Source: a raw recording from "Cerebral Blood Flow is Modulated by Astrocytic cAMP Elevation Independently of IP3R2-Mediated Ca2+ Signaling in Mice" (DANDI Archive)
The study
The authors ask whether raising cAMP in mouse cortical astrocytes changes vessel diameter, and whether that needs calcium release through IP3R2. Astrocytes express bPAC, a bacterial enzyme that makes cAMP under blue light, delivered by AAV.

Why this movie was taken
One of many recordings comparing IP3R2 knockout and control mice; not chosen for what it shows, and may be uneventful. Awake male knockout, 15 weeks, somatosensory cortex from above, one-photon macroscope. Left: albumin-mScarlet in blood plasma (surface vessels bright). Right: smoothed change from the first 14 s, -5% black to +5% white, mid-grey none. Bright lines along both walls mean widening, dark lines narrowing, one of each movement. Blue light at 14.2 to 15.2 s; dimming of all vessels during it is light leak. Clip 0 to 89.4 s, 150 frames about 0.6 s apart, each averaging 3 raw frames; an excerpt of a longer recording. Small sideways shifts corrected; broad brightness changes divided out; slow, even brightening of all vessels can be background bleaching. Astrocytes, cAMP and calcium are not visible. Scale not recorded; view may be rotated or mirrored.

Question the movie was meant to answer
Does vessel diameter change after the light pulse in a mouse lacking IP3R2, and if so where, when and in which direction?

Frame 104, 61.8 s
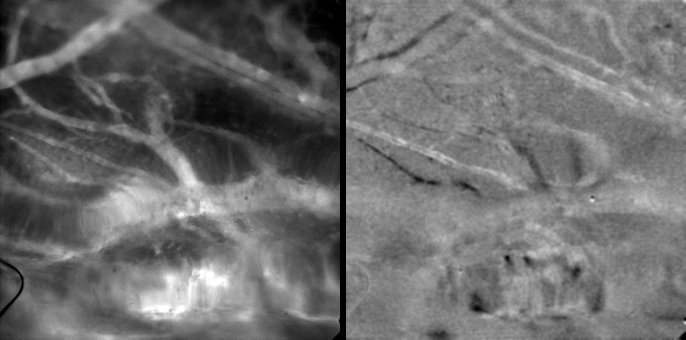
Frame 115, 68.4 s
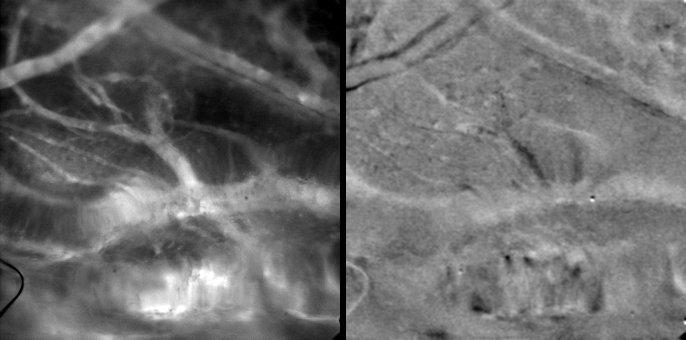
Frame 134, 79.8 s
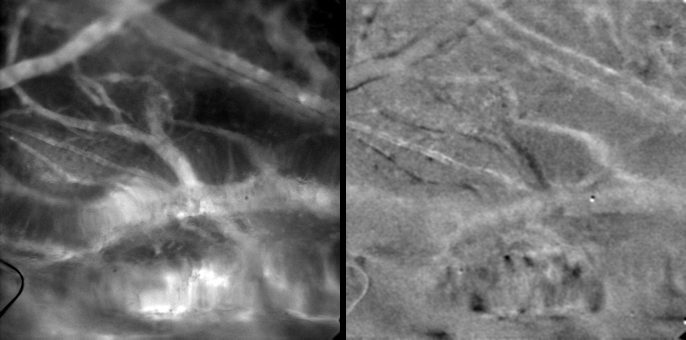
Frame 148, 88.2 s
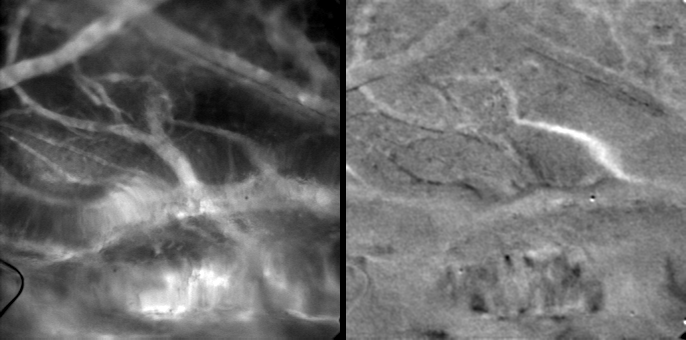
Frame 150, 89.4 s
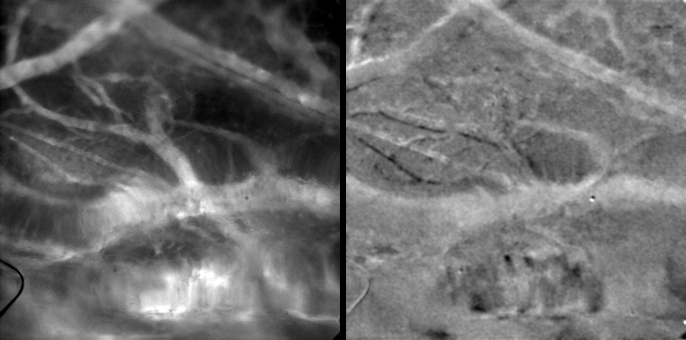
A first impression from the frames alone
An isolated bright bolus crosses one small vessel toward the trunk without widening it. At 87.6 s the vessel lights up, strongest upstream; at 88.2 s the trunk end is brightest while upstream fades; by the next frame it has left. The notes measured a rise of about a quarter with no widening and no matching dark edge. Most neighbouring vessels do not brighten in that frame, so this is more local than the trunk surges, although the trunk surges about a second later. A transient supply of almost cell-free plasma to one branch, or release of a stalled plasma column, would look like this (inference). It comes 73 s after the pulse and is a single event, so a link to cAMP is not supported.

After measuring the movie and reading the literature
Plasma-rich packet probably crosses a small surface vessel
In one awake mouse, a small vessel on the brain surface briefly brightened, first upstream and then downstream, without widening, most likely as a passing stretch of blood with fewer red cells; it was the strongest of eight strong brightness episodes in that vessel, four of which clearly ran the same way.

What could not be tested comes first: red cells were not imaged, the 5 Hz raw frames were not available, and the source paper could not be opened.

Late in the clip one slender vessel lights up along a winding course. At 87.6 s the whole path is brighter by about 6-8 grey levels; at 88.2 s the upstream end is back to normal while the downstream part has doubled its rise; at 88.8 s the downstream part is darker than usual. Local contrast rises 35-40%, fitted width changes by 0.1 px or less, and neither image shift nor sharpness changes. The observation holds, over a longer course than the first reader gave.

Its reading as a lone event does not. The vessel has 8 strong episodes; 4 run upstream first (2 dark, 2 bright including this one), 1 overlaps the blue light, and 3 are not ordered, among them a bright upstream episode at 48.6 s that never appears downstream. Outside the event, downstream brightness follows upstream by one frame (r = 0.66; shuffle maximum 0.36), although flanks carry a negative zero-lag correlation. The event is the extreme (z 20; other bright excursions reach about 8).

Elsewhere the support is thin. Of two movies tested by hand, one (same mouse) shows side branches leading a vessel by a frame (r = 0.90), yet its drawn path, like the wild-type vein, correlates best at zero lag. I make no claim for mice in general.

Could the preparation of the movie produce it? Averaging three raw frames cannot by itself reverse which end is brightest, but it leaves the order resting on two frames, so a gradual change with different timing at each end could look like travel. Division by broad brightness can push neighbours in opposite directions and may explain the negative flank correlations, but not a narrow vessel-shaped rise seen in both panels. The event lies in the last frames of the excerpt, so its aftermath is cut off and the running baseline is one-sided; the rise remains against the whole-movie median.

The best explanation, inferred, is a stretch of blood with fewer red cells passing along a probable venule (about 70%). 'Almost cell-free' and 'stalled column' go beyond the data. The trunk was darker than its baseline at 147-148, so onward passage is not shown. The trigger is unknown: artery widening coincides here, but two larger widenings came with dark episodes. No link to cAMP or the knockout is supported.

The nearest paper opened, PMC6750893, already describes fluctuating red-cell distribution in cortical capillaries. What may be new is following a packet along a surface vessel with this label. Raw frames and labelled red cells would decide.

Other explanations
Release of one stalled plasma column, 10%. For: isolated, strong, with undershoot, end of clip. Against: other ordered episodes in the same vessel (3 besides this one of 8) and no held bright or dark column beforehand. Not tested at 5 Hz.
Optical change of red cells with speed rather than their number, 10%. It could light a segment together; the one-frame lag argues against it but does not exclude a flow change spreading along the vessel.
Averaging or processing, 3%. See full report.
Widening, 3%: fitted width changes by -0.10 and +0.08 px while amplitude rises 35-40%.
Focus or sideways movement, 2%: shift <=0.04 px, sharpness unchanged.
cAMP pulse, 2%: 73 s earlier; an ordered dark episode precedes the pulse at 10.2 s.

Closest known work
Nearest: PMC6750893 (passages opened). Mouse cortex measurements and simulation: flow and red-cell distribution fluctuate in time through uneven splitting at bifurcations. Same: spontaneous fluctuations in red-cell content. Differs: capillary bifurcations, largely time-averaged. Left as new: one packet followed along one surface vessel with this label, if it is a packet.
PMC9270315 (passages opened): model of haematocrit oscillation; theory only.
PMC7571285 (passages opened): artificial networks; widening one channel redistributes red cells; in vitro.
PMC9606131 (passages opened): the albumin label; red cells are dark stripes in capillaries and speed comes from a two-point cross-correlogram. Same: contrast and lag method. Differs: single cells, two-photon.
PMC10487464 (passages opened): same label and macroscope in awake mice; arteriole diameter only in the passages read.

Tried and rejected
Automatic directional screen: not specific. First wild-type trunk path missed the vessel and showed no lag; redrawn. Artery-width trigger: weak and inconsistent. The a check detector counts widening as well as packets, so its totals were not used. A 6-MAD count in rec_16130394 gave no events because fluctuations there are large throughout. In that movie branches against the large vein gave r = -0.57 at lag 0 and 0.56 at +2; with rhythmic signals such lags are ambiguous. No further pixel test was run at the check: the call budget was down to the hand-in.

